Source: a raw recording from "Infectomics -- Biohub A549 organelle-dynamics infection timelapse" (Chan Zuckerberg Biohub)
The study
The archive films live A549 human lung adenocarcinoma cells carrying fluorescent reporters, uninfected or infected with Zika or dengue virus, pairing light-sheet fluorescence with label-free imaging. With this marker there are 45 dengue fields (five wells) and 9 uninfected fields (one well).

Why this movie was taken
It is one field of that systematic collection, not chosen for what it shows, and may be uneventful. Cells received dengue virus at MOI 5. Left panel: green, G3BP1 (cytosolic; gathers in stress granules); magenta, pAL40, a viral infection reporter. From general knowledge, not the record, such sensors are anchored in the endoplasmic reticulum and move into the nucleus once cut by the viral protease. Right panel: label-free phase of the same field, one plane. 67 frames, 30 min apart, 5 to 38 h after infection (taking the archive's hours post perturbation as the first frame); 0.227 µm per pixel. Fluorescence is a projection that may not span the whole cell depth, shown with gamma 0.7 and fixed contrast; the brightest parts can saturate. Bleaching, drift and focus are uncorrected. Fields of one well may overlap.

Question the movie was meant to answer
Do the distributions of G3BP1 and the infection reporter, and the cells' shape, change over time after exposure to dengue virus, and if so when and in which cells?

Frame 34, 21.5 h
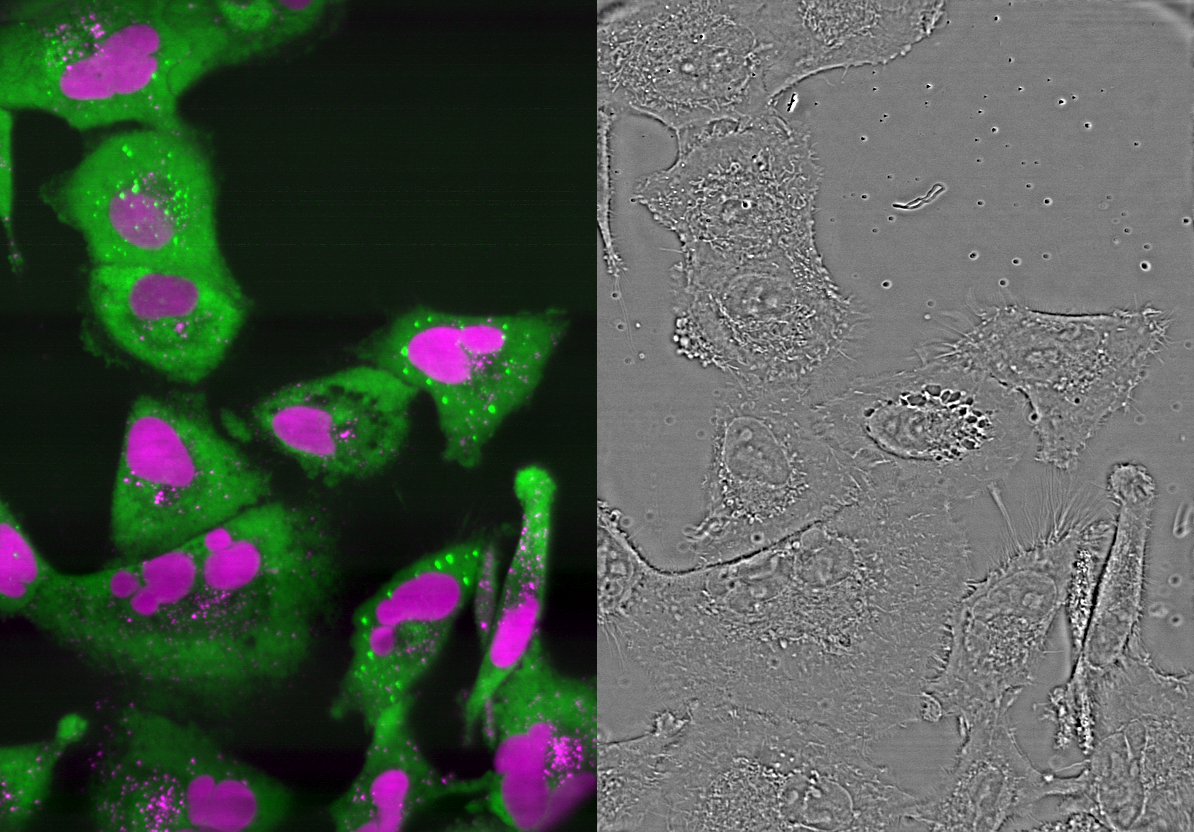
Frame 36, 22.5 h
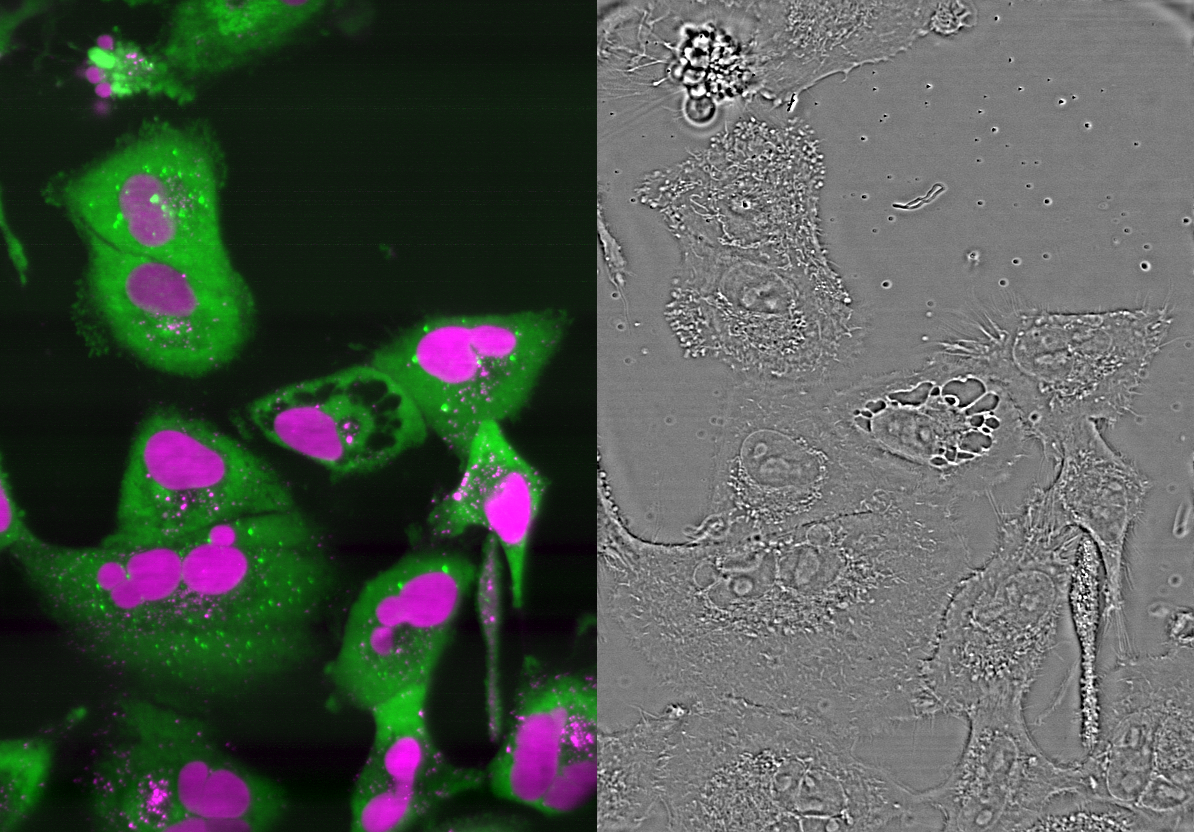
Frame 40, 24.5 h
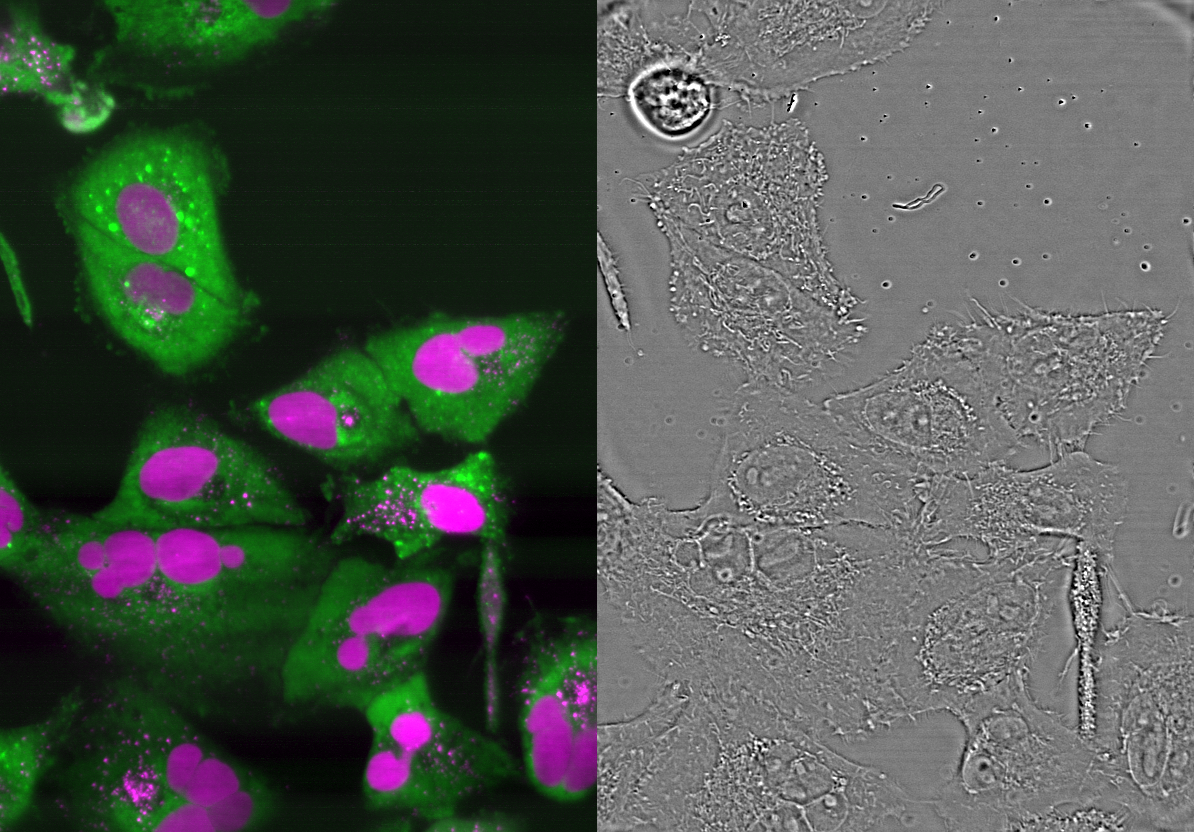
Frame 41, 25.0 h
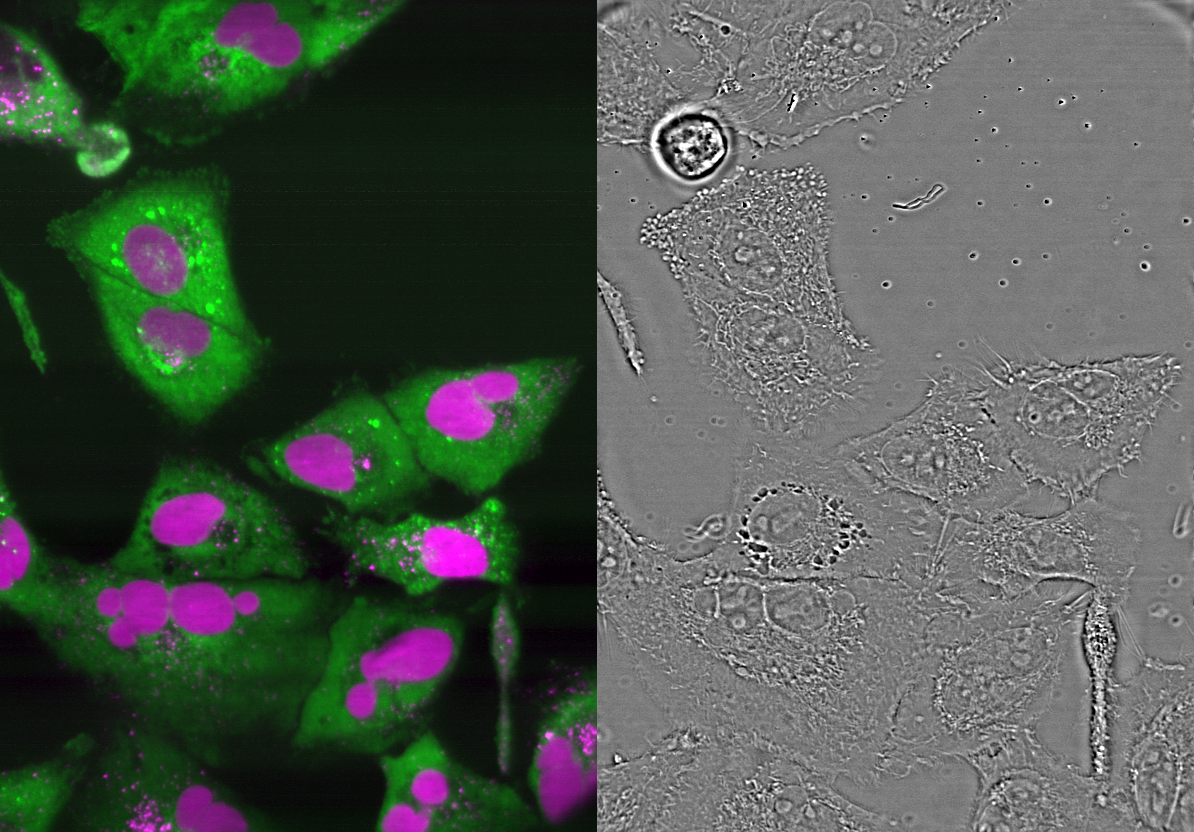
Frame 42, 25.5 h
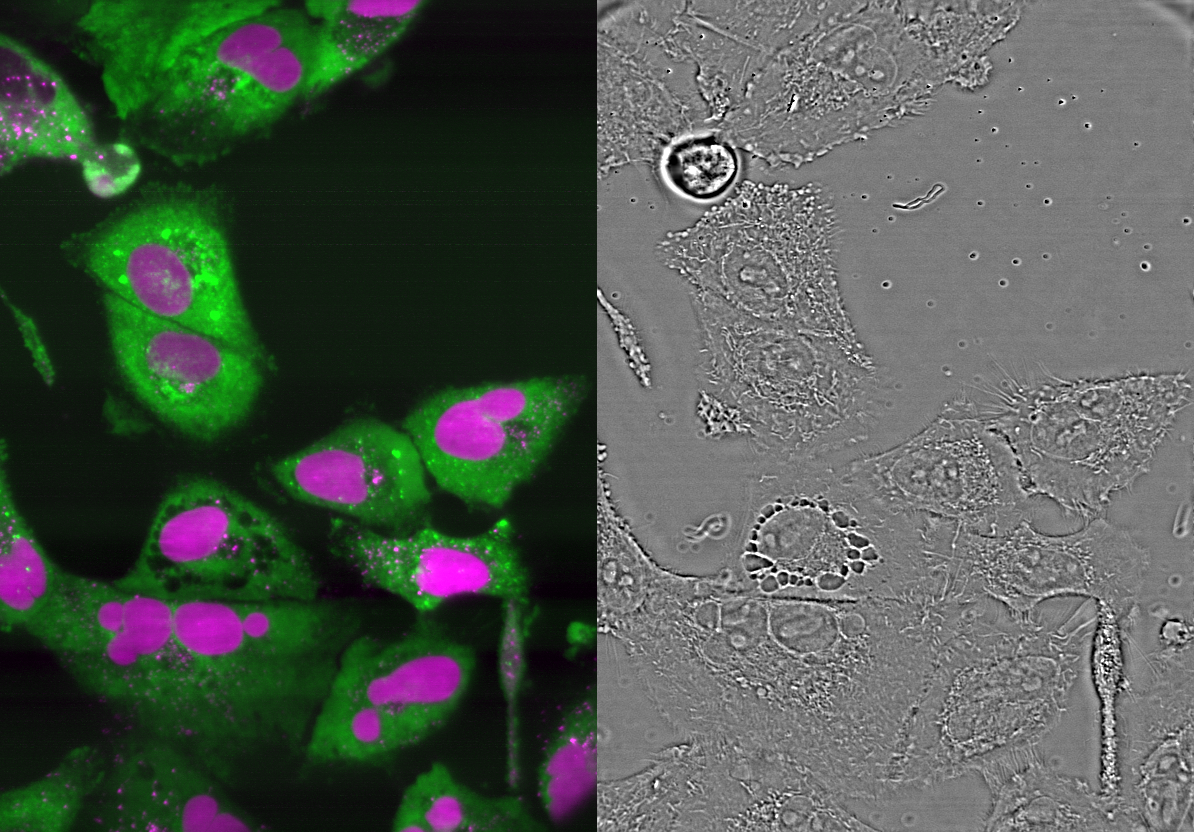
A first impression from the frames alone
Infected cells inflate perinuclear vacuoles, fuse them into a few large chambers, then collapse them and stay spread. The frames show compartments that exclude both markers appearing around the nucleus within half an hour. They swell, merge into fewer and larger chambers, and vanish in about two to five hours while the cell stays attached and its nucleus keeps pAL40. Vacuolation is usually read as a step toward death, but several cells reverse it and live for hours afterwards. Fusion followed by emptying suggests a fluid-balance failure that the cell corrects. Swollen endolysosomes fit best (inference); dilated ER or a replication-linked membrane store is also possible. Neither marker identifies the membrane.

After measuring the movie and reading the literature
Dengue-infected cells inflate and then lose large vacuoles
In a film of dengue-infected lung cells, six followed cells filled with clear bubbles around the nucleus that became fewer and larger and were gone again within about 1.5 to 5 hours; two of the six stayed attached for more than nine hours afterwards and three died within about five.

What is not settled comes first. The link to infection rests on two sampled fields of a single control well, the one objective comparison of dengue and control fields failed, and no marker identifies the membrane. Cause and mechanism are therefore untested.

What is seen is clear. Six dengue-infected cells in this movie, all with nuclear pAL40, inflate compartments around the nucleus and all six lose them in about 1.5-5 hours. In the best case, one of two sisters, the cell is smooth at frame 33, has small vacuoles at 34, a few large chambers at 36-38, and is smooth at 40. The G3BP1-free area beside its nucleus runs 2, 37, 101, 125, 139, 124, 54, 4 µm², including some false outline, while its largest hole grows from 8 to about 98 µm². Its sister gives a similar curve. In the other four, timing comes mainly from phase; the detector fails in the giant cell and gives a false early signal in the strong pAL40 daughter.

Projection is unlikely to have produced this. The single-plane phase image shows walls where projected G3BP1 shows holes, with clean neighbours in the same frame, and 14 of 15 credible holes in three cells retain only 13-28% of adjacent G3BP1. Projection could hide small vacuoles, and 30 min sampling hides individual fusions, so 'fusion' is inferred from coarsening.

At least five more cells clear in three other dengue wells. Others do not: a binucleate cell in B3 dies straight from the vacuolated state, and cells in B3 and A2 keep chambers to the end. No comparable episode was found in the two control fields.

Recovery is often brief. After clearing, one sister lasts about 13 hours and the other at least 9.5, but three of six cells die within about 3-5 hours and one rounds up and blebs. One neighbour dies with no episode seen. So vacuolation need not mean prompt death, but whether it raises the risk of death cannot be judged from these selected cells.

Rapid, reversible, coalescing vacuoles resemble drug-induced endolysosomal swelling reported in A549 and other cells (PMC10803372). Zika vacuoles are instead described as ER-derived and leading to death (PMC6971992). I lean slightly to endolysosomes. Massive flavivirus vacuolation is known; spontaneous clearing in dengue-infected cells is what I did not find in print, with the key Zika paper unreadable and a live dengue ER-reporter paper seen only in search text. Frame-by-frame scoring of all 45 dengue and 9 control fields, and ER and lysosome markers, would decide it.

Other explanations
1. Dilated ER, paraptosis-like: about 40% as the compartment. FOR: Zika vacuoles are reported as ER-derived; chambers hug the nucleus. AGAINST: reported course ends in death, here some cells clear and persist. Not excluded.
2. Gaps under or through the cell: about 5%. AGAINST: 14 of 15 measured holes in A-C keep 13-28% of adjacent G3BP1, walls are polygonal and shared, growth starts from small vesicles. Not tested for the flat late chambers of the giant cell.
3. Virus-independent cause (light, ageing, handling): about 12%. AGAINST: no episode in 2 control fields. FOR: single control well, sampled frames, failed classifier, onset in B and in two B3 cells near the 40-41 field jump.
4. Focus, projection or display artefact: under 2%. Single-plane phase and projected fluorescence agree while neighbours in the same frame are clean.
5. Simply an early stage of death: about 20%. FOR: 3 of 6 die within about 5 h; the B3 binucleate cell dies while vacuolated. AGAINST: A and B; and one cell dies with no episode seen (a sub-30-min episode cannot be excluded).

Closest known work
Nearest opened, same biology: PMC6971992 (passages), a review citing Monel et al. 2017: time-lapse and electron microscopy of ER-derived vacuoles in Zika-infected cells ending in paraptosis-like death. Same: massive flavivirus vacuolation seen live. Differs: Zika; no clearing in the passages read. Monel itself (PMC5470047) could not be opened, so whether it shows dengue or reversal is unchecked.
Nearest opened, same form: PMC10803372 (passages): drug-induced, rapid, reversible late endosome/lysosome vacuolation, including A549, with apparent coalescence and collapse after washout (washout shown in DU145). Not viral.
PMC7508361 (opened, passages): Zika-infected myoblasts with paraptosis-like vacuolation; no clearing in those passages.
Not opened, search text only: PMC11581322 (BK polyomavirus, transient vacuolation in renal cells at very high dose); PMC9640912 (live ER reporter in dengue infection, possible overlap); PMC8121593 (dengue exposure vacuolates monocytic phagocytes); PMC7212415 (fish nodavirus, fusing lysosomal vacuoles with death).
Left as possibly new: spontaneous clearing of such vacuoles in individual dengue-infected cells, with survival of some.

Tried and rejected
Whole-field G3BP1 hole detector: outlined gaps between cells and control nuclei; kept only near tracked nuclei with overlays checked, where it still failed for G and for C before onset.
Phase-texture random forest trained on the main movie: rose late in dengue fields (main 252 to 877 µm², B3 261 to 1722, A3 642 to 1846, A2 1320 to 2097 with a dip between), stayed at 98-552 in control A1_001001, but read 775-1381 in control A1_002001. It does not discriminate and is not used in support.
A control cell at frames 50-57 that looked vacuolated at low zoom is granular and dying, without foam or chambers.
Effect of vacuolation on death risk: not tested, too few cells and selected on vacuolation.

